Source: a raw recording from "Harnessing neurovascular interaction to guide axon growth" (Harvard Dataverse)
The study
The authors grow human brain endothelial cells (hCMEC/D3, unlabelled) with GFP-labelled human brain pericytes in a collagen/hyaluronan gel inside a microfluidic device, where they form microvessels, and test the vessels' barrier and their relation to axons. No neurons or axons are described in this assay.

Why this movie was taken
It is one of many stage positions filmed for the barrier assay, in which 4-kDa FITC-dextran is perfused through the gel, outside the vessels, with or without 10 U/mL thrombin. The file name says static (read as grown without flow) and names no thrombin; day 5 is per the paper. Live, single confocal plane. Grey is 488 nm fluorescence, shared by GFP (bright cells) and dextran (diffuse); dye-excluding cells or lumens look dark. 59 frames, 61.1 s apart, 0 to 59.0 min; 0.82 µm/pixel, field about 630 µm wide. Time 0 is the first frame; perfusion onset and pump rate are unrecorded. Fixed contrast, gamma 0.7, smoothed and shrunk. Not registered, so drift can move cells or take them out of the plane; abrupt view changes at frames 2, 3, 4, 5 and 28 are imaging artefacts. The field need not contain a lumen.

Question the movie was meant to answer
How does dextran signal change over time in the gel and within any microvessel lumens in view?

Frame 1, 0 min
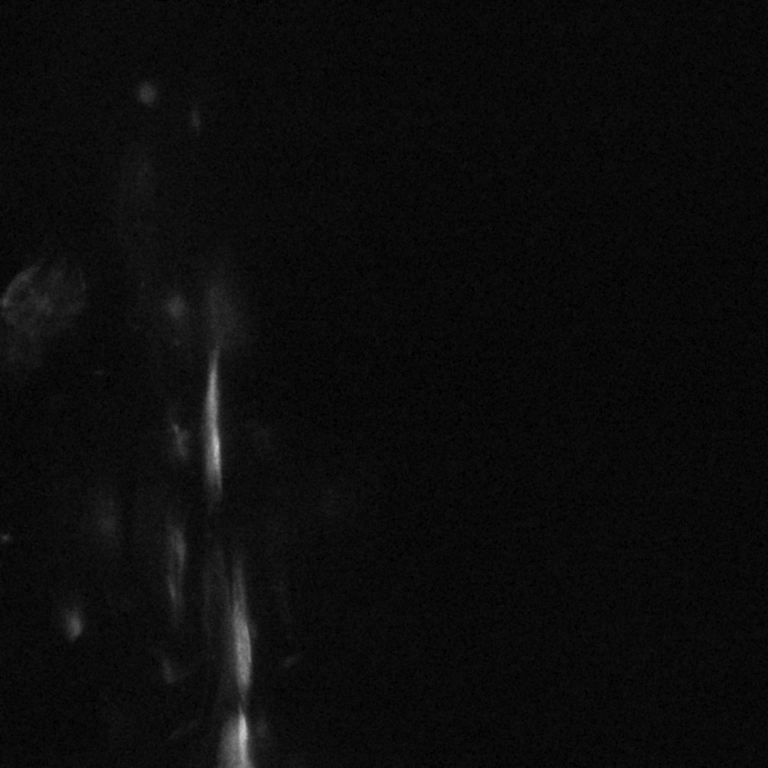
Brain endothelial cells (hCMEC/D3) build microvessels in this collagen/hyaluronan gel, and pericytes, which in brain capillaries wrap the outer wall, help stabilise the tubes and their junctions. A tight endothelium seals the gaps between its cells, so even a small tracer such as 4-kDa dextran should cross slowly. Here the dextran is supplied from the gel side, so the assay asks how fast it spreads through the matrix and whether any lumen stays darker than its surroundings. Thrombin would be expected to loosen the junctions, but the file name mentions none.

At this moment the gel holds no detectable dextran: the matrix away from the cells, including the close-up region, sits at background. The signal therefore comes almost entirely from GFP pericytes. Several are stretched into spindles, the longest over 100 µm, and lie end to end along a shared axis. They may be following a vessel or the edge of the gel; the frame cannot tell which. A broad, dim, rounded body about 70 µm across could be a spread cell or a cluster. The endothelial cells are unlabelled and, without tracer around them, invisible, so neither a lumen nor its barrier can be judged yet.

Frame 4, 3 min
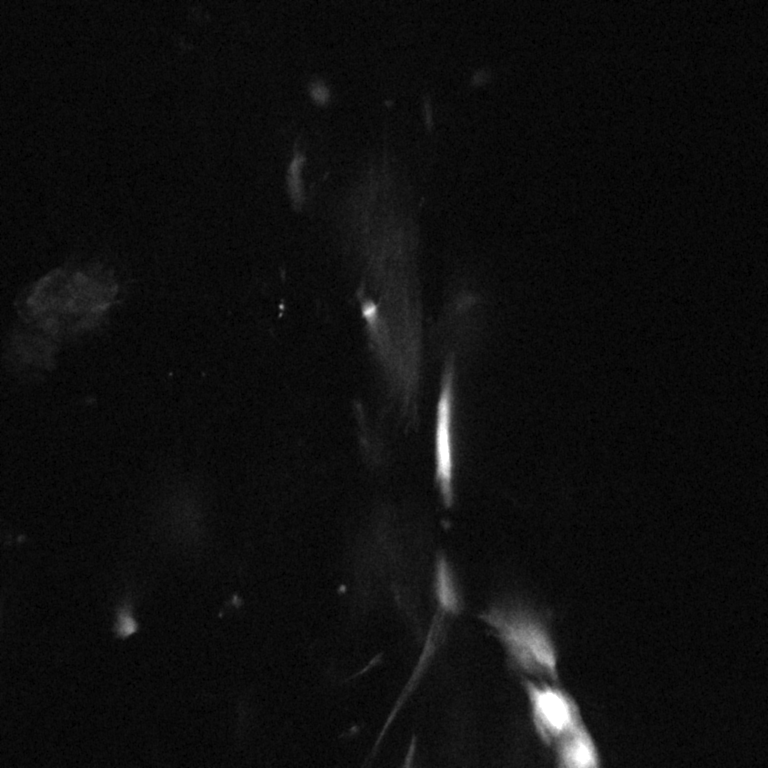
The dextran has still not arrived: the gel between and beyond the pericytes stays at its starting background, so neither its spread nor the endothelial barrier is being tested yet.

The pericytes did not migrate into these new positions. The long spindle cell shifts sideways by about 190 µm in three minutes, whereas crawling pericytes usually cover around a micrometre per minute or less. The shift belongs to the known view artefact, but the rounded body moves only about 20 µm, so a simple sideways stage shift cannot explain it all. Soft gel deforming, perhaps under fluid pressure, or distortion in the scan could contribute.

The brighter GFP and newly visible cells probably reflect a changed plane or view, not expression. They also revise the earlier picture: the single end-to-end file now separates below the spindle into a thin process and a chain of bright, broad cells. This could trace a vessel branch, but without tracer no lumen can be identified.

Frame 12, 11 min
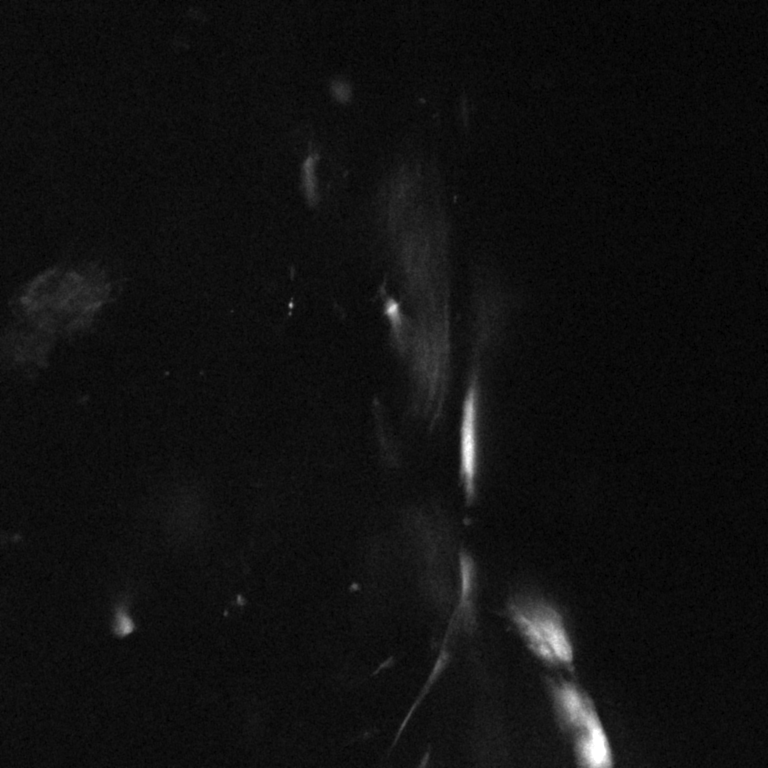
Dextran begins to reach the gel during these eight minutes. From about 7-8 min a faint, diffuse signal lifts the matrix around the rounded body above its starting background, to roughly one and a half times that level by 11 min, while the space beyond the spindle pericyte hardly changes. Upper and lower parts of the gel brighten almost together, so no sharp front crosses the field. That suits a small tracer: 3-kDa dextran diffuses at about 130 µm²/s in water (PMC3821608), enough to spread a few hundred micrometres in ten minutes and smooth any front. The signal is still too weak to test endothelial permeability.

The pericytes keep their shapes and neighbours. The spindle cell moves about 15 µm toward the dark side in the first minute, at a known view change, then drifts a few micrometres out, back and out again, ending about 20 µm from its start. Such reversals in step with its broad neighbour are not crawling. The rounded body moves about 5 µm the opposite way, and displacement grows across the gel between them, which fits gel stretching or scan distortion better than stage drift alone.

Beside the spindle, a broad, dim pericyte or group shows faint lengthwise striations, possibly cytoskeletal bundles. The dark strip between them merely lacks GFP; it cannot yet be called a lumen.

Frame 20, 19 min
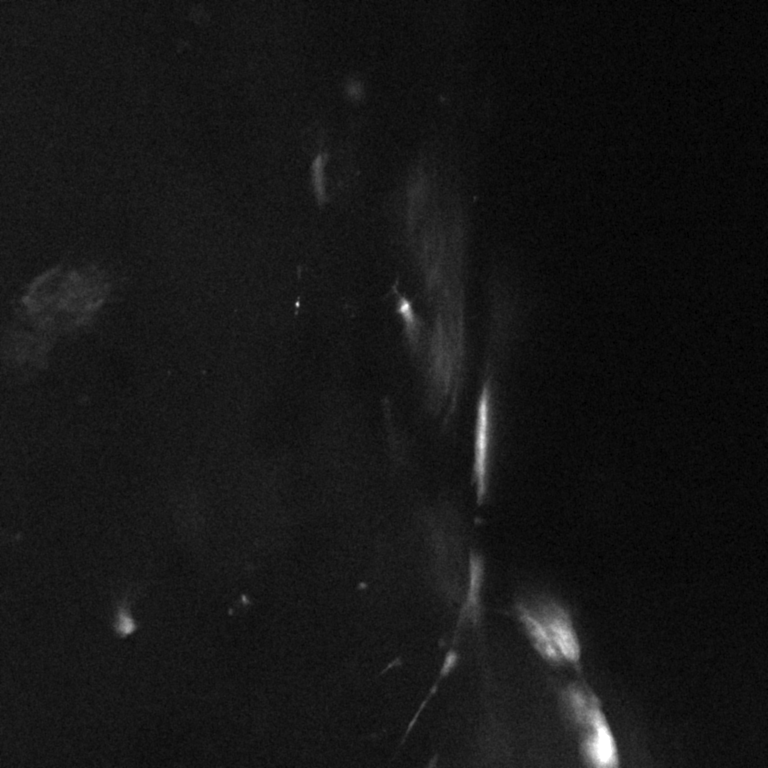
Dextran is now loading this part of the gel at an increasing pace: the diffuse signal in the matrix around the rounded body roughly doubles over these eight minutes and fades toward the spindle pericyte. The wedge between the thin pericyte process and the bright pericyte chain also fills, gaining slightly more signal than the gel by 19 min. Beyond the pericyte line, the space stays near its starting level. The line therefore roughly marks a transport boundary, though three explanations remain: a large lumen sealed by endothelium, a gel edge or device wall that excludes tracer, or simply a front that has not crossed yet. The dark side spans over 200 µm with no opposite wall in view, so calling it a lumen would be premature.

The spindle pericyte and its broad neighbour shift together about 10-12 µm toward the dark side, while the rounded body barely moves. Shared, graded motion again argues against crawling; perfusion pressure may be deforming the gel. The thin pericyte process now looks beaded, perhaps because it has tilted through the focal plane.

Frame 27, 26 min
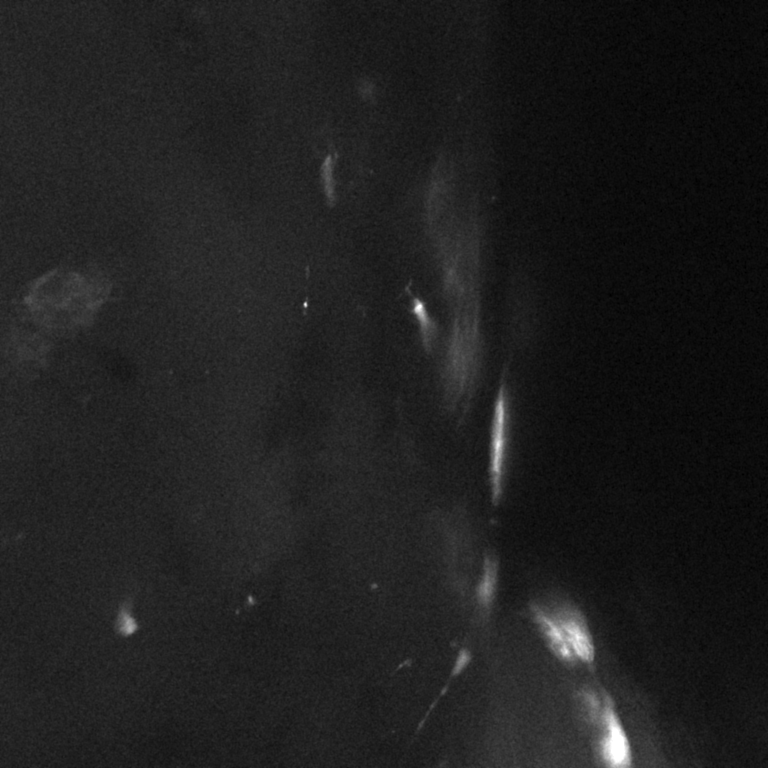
Dextran keeps loading the gel on the rounded-body side, and the signal there rises steadily and unevenly. Small areas below the rounded body and toward the middle of the gel stay darker; these could be unlabelled endothelial cells or lumens excluding tracer, or just denser matrix, and none has a clear wall.

Tracer-like signal also fills the wedge between the thin pericyte process and the bright pericyte chain, with only a faint glow outside the chain. That refines the earlier boundary: it bends outward to follow the chain. Higher up, however, the edge stays nearly straight even where no pericyte is in view, so a gel margin, device wall or optical step now seems likelier than a vessel wall. The far side remains near background, and permeability is still unresolved.

The spindle pericyte shifts another 13 µm or so, about half of it between 20 and 21 min, then slows to a near stop. The rounded body moves only a micrometre or two, again suggesting stretch, perhaps a pressure step relaxing through soft gel, rather than migration.

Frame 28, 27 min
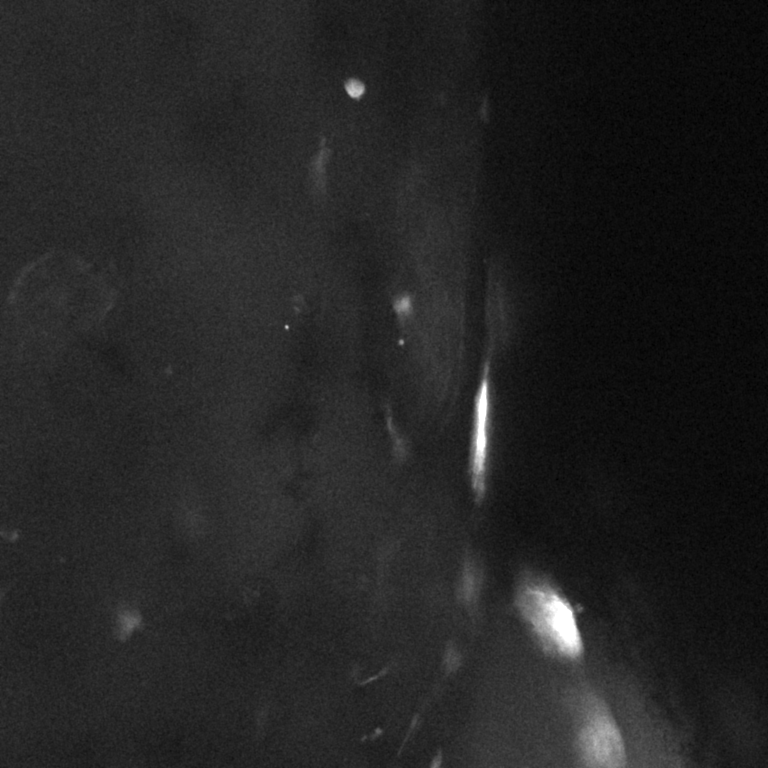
The tissue itself probably changed little in this minute. Spindle, broad cells and rounded body all change sharpness at once, as expected from the known view change at this frame, so the spindle pericyte's stronger GFP means better focus, not expression. Its roughly 15 µm shift toward the gel interior is not crawling either.

The new plane still adds information. Dextran fills the gel here too, and its edge persists, shifted inward with the spindle pericyte. An edge that follows the cells makes a fixed optical step less likely and favours a gel margin, though a large vessel wall remains possible.

The rounded body now appears as a thin GFP outline about 85 µm across, perhaps a spread or hollow pericyte cluster. Its interior is about as bright as the surrounding gel, so it shows no sign of a tracer-excluding lumen. A narrow dark strip between the broad pericyte and the spindle's upper extension is a better candidate, but it could be a cleft or simply lie beyond the gel edge. Permeability remains unresolved.

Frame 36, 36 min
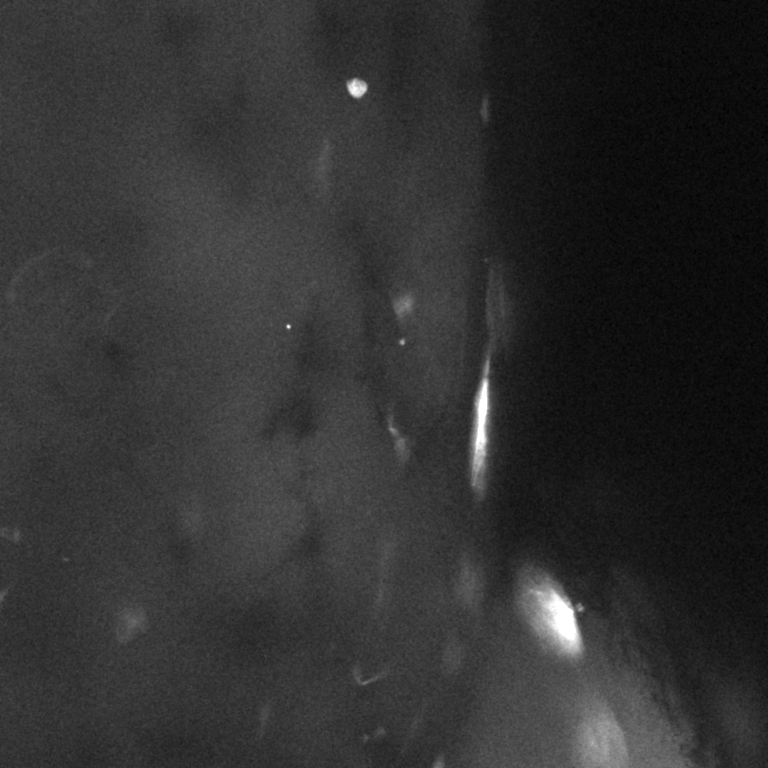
Dextran keeps accumulating in the gel over these nine minutes, brightening the matrix on the rounded-body side and inside the bright pericyte chain. The rounded body's GFP outline now fades into the rising tracer and its interior brightens with the gel, further evidence against a sealed lumen there. In mid-gel, compact patches and a slender track brighten less than their surroundings. Unlabelled endothelial cells or narrow lumens excluding tracer could explain this, but so could dense matrix, and no wall closes around them.

The wide space beyond the spindle pericyte remains dark. Only outside the lower chain does a faint, streaked glow strengthen, perhaps tracer seeping past the gel margin or scattered from below the plane.

The spindle pericyte shifts about 12 µm toward the gel interior by 31-32 min, then returns by 36 min; deeper cells move progressively less. Such graded recoil suggests elastic gel deformation, though distorted scanning could contribute. Endothelial permeability still cannot be judged without an identifiable lumen.

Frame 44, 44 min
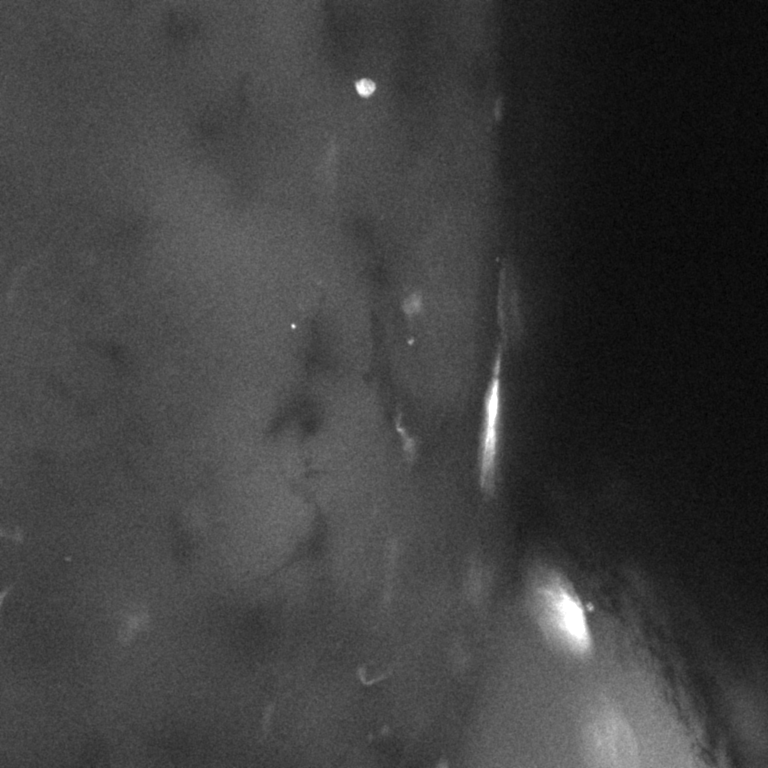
Dextran continues to load the gel steadily over these eight minutes, brightening the matrix on the rounded-body side and the wedge inside the bright pericyte chain, while the space beyond the spindle pericyte stays nearly dark. The rounded body's outline has almost vanished into this signal.

The mid-gel dark patches and slender track keep their jagged, partly branched shapes as contrast grows. A 4-kDa tracer should diffuse across 10-20 µm within seconds, so slow penetration alone is unlikely. Unlabelled endothelial cells or narrow sealed lumens now seem likelier, though tracer-poor matrix remains possible.

Outside the chain, a streaked dark band lies between the wedge and a strengthening outer glow. Smooth scatter would not leave such a gap; this could be a tracer-excluding cell layer or a ragged gel margin.

The spindle pericyte creeps about 8 µm toward the dark side. That pace would fit crawling, but neighbours follow and deeper structures move less, so slow gel deformation is likelier. Endothelial permeability remains unmeasured.

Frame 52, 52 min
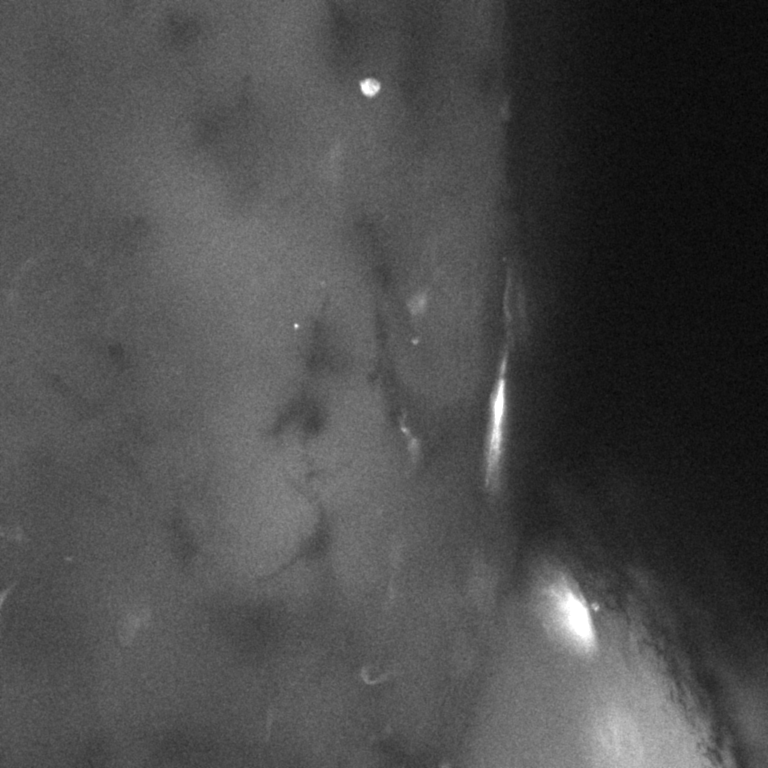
Dextran keeps accumulating in the gel and in the wedge inside the bright pericyte chain at about the same rate as in the previous eight minutes, yet still does not visibly fill the space beyond the spindle pericyte. Freely diffusing 4-kDa tracer should have covered several hundred micrometres in the more than 40 minutes since arrival, so the uncrossed front suggested at 19 min is now unlikely. A solid device wall, a flushed channel or a sealed endothelial wall could each hold this edge.

In mid-gel, the tracer-poor patches keep their outlines, and a curved dark thread only a few micrometres wide joins one of them. The patches still show about two-thirds of the surrounding signal, as expected if thin cells fill only part of the optical section, or if tracer partly enters them. The thread suits a process of an unlabelled endothelial cell better than an open lumen, though a dense matrix strand would look similar. Outside the chain, streaks brighten around the persisting dark band, pointing to a ragged margin or a cell layer.

The spindle and chain pericytes creep together about 4-5 µm toward the dark side, while the deepest cells barely move, which fits continued gel deformation. Permeability remains unmeasured.

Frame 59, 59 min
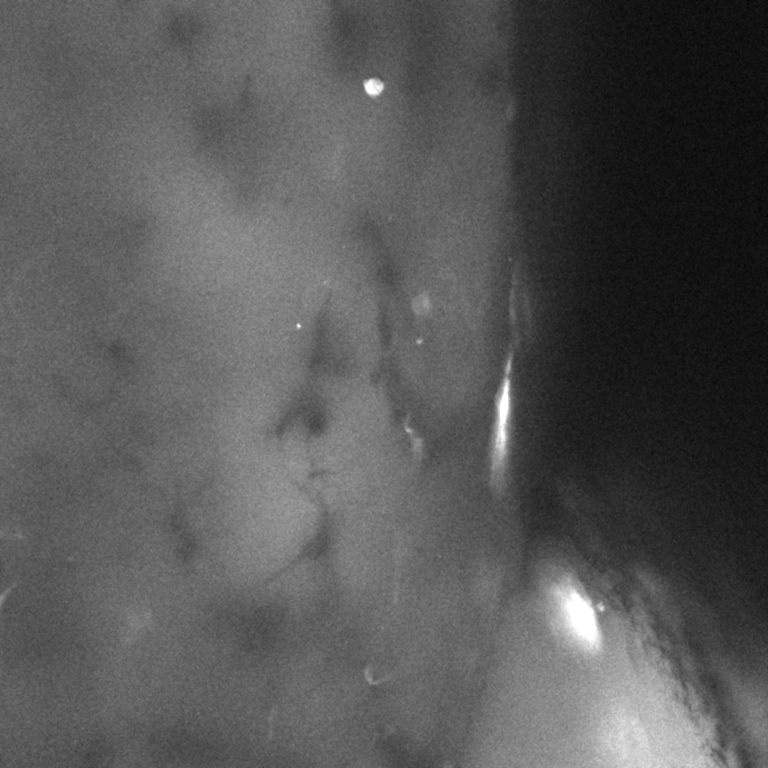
Dextran is still loading the gel at the end of the recording: the matrix brightens by about a fifth in these seven minutes, at an undiminished rate and with no plateau, and the wedge inside the bright pericyte chain and the streaks outside it brighten too. The space beyond the spindle pericyte stays dark apart from a faint haze, strongest near its edge. Well away from the edge, that haze has kept to about 4% of the gel signal since 36 min, which fits light scattered from the gel better than tracer building up through a leak.

The edge moves about 4-5 µm outward with the spindle and chain pericytes, while deeper structures move about 2-3 µm and the farthest hardly at all. If the gel is really stretching, the boundary is yielding, which weakens the solid-wall explanation given at 52 min; a flushed channel or flexible cell layer fits better, though scan distortion could mimic this.

The mid-gel dark patches and thread keep their outlines, so whatever excludes tracer there, probably unlabelled endothelial cells, has not opened detectably. The movie therefore shows tracer entering the gel from about 7-8 min, but without an identifiable lumen it cannot measure endothelial permeability.

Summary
Brain endothelial cells form tubes in this gel, and pericytes support them; a tight endothelium should slow dextran crossing from gel to lumen. For the first six minutes or so the gel held no clear tracer, so nearly all signal came from GFP pericytes, many stretched along a shared axis. Dextran became detectable at about 7-8 min and was faint but clear by 11 min. Its rise sped up until about 36 min, then continued nearly steadily, without a plateau by 59 min. It also filled the wedge inside the bright pericyte chain, which ended brighter than the neighbouring gel. The space beyond the spindle pericyte stayed dark apart from a faint haze. Away from the edge, the haze kept pace with the gel signal, as scattered light would, so something sealed, solid or flushed probably holds that boundary. Unlabelled structures in mid-gel stayed tracer-poor with stable outlines.

No pericyte convincingly crawled. After the early view changes, the spindle pericyte and its neighbours shifted together while deeper cells moved less, which suggests gel deformation or scan distortion. The 27 min change in sharpness was an imaging artefact.

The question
The movie answers the question partly. For the gel, the answer is clear in direction: dextran is undetectable at 0 and 3 min, faint at 11 min, plain by 19 min, brighter at 44 min and brightest at 59 min, still rising and uneven. Onset at 7-8 min comes from the intervening frames, and without a calibration or known perfusion start it gives neither concentration nor diffusion rate.

For lumens, the movie gives no answer. The large dark space lacks an opposite wall in view, and the mid-gel dark patches at 44 and 59 min lack closed walls. Neither is an identifiable lumen, so barrier permeability cannot be measured, and no thrombin effect can be inferred.

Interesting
1. Branched, tracer-poor patches joined by a thin thread persist in mid-gel to 59 min, keeping about two-thirds of the surrounding signal. They are probably unlabelled endothelial cells or sprouts whose membranes exclude dextran and fill only part of the optical section, though dense matrix or partial tracer entry is possible (moderate confidence). Staining this position for CD31 and collagen, with a z-stack, would distinguish them.

2. The wedge inside the pericyte chain overtakes the neighbouring gel between 11 and 19 min and stays brighter; in the later plane a streaked dark band borders it. It may be a fluid pocket holding more tracer than matrix, bounded by a cell layer or ragged gel margin; scattered GFP light may add to it (low to moderate confidence). Spectrally separate dextran, photobleaching recovery and endothelial staining would test this.

3. The tracer boundary and edge pericytes move outward together, about 4-5 µm from 52 to 59 min, while the deepest cells barely move. Fluid pressure may be stretching soft gel, which could load pericytes mechanically; scan distortion could mimic this (low confidence). Embedded beads, a fixed reference grid and pressure steps would test it.

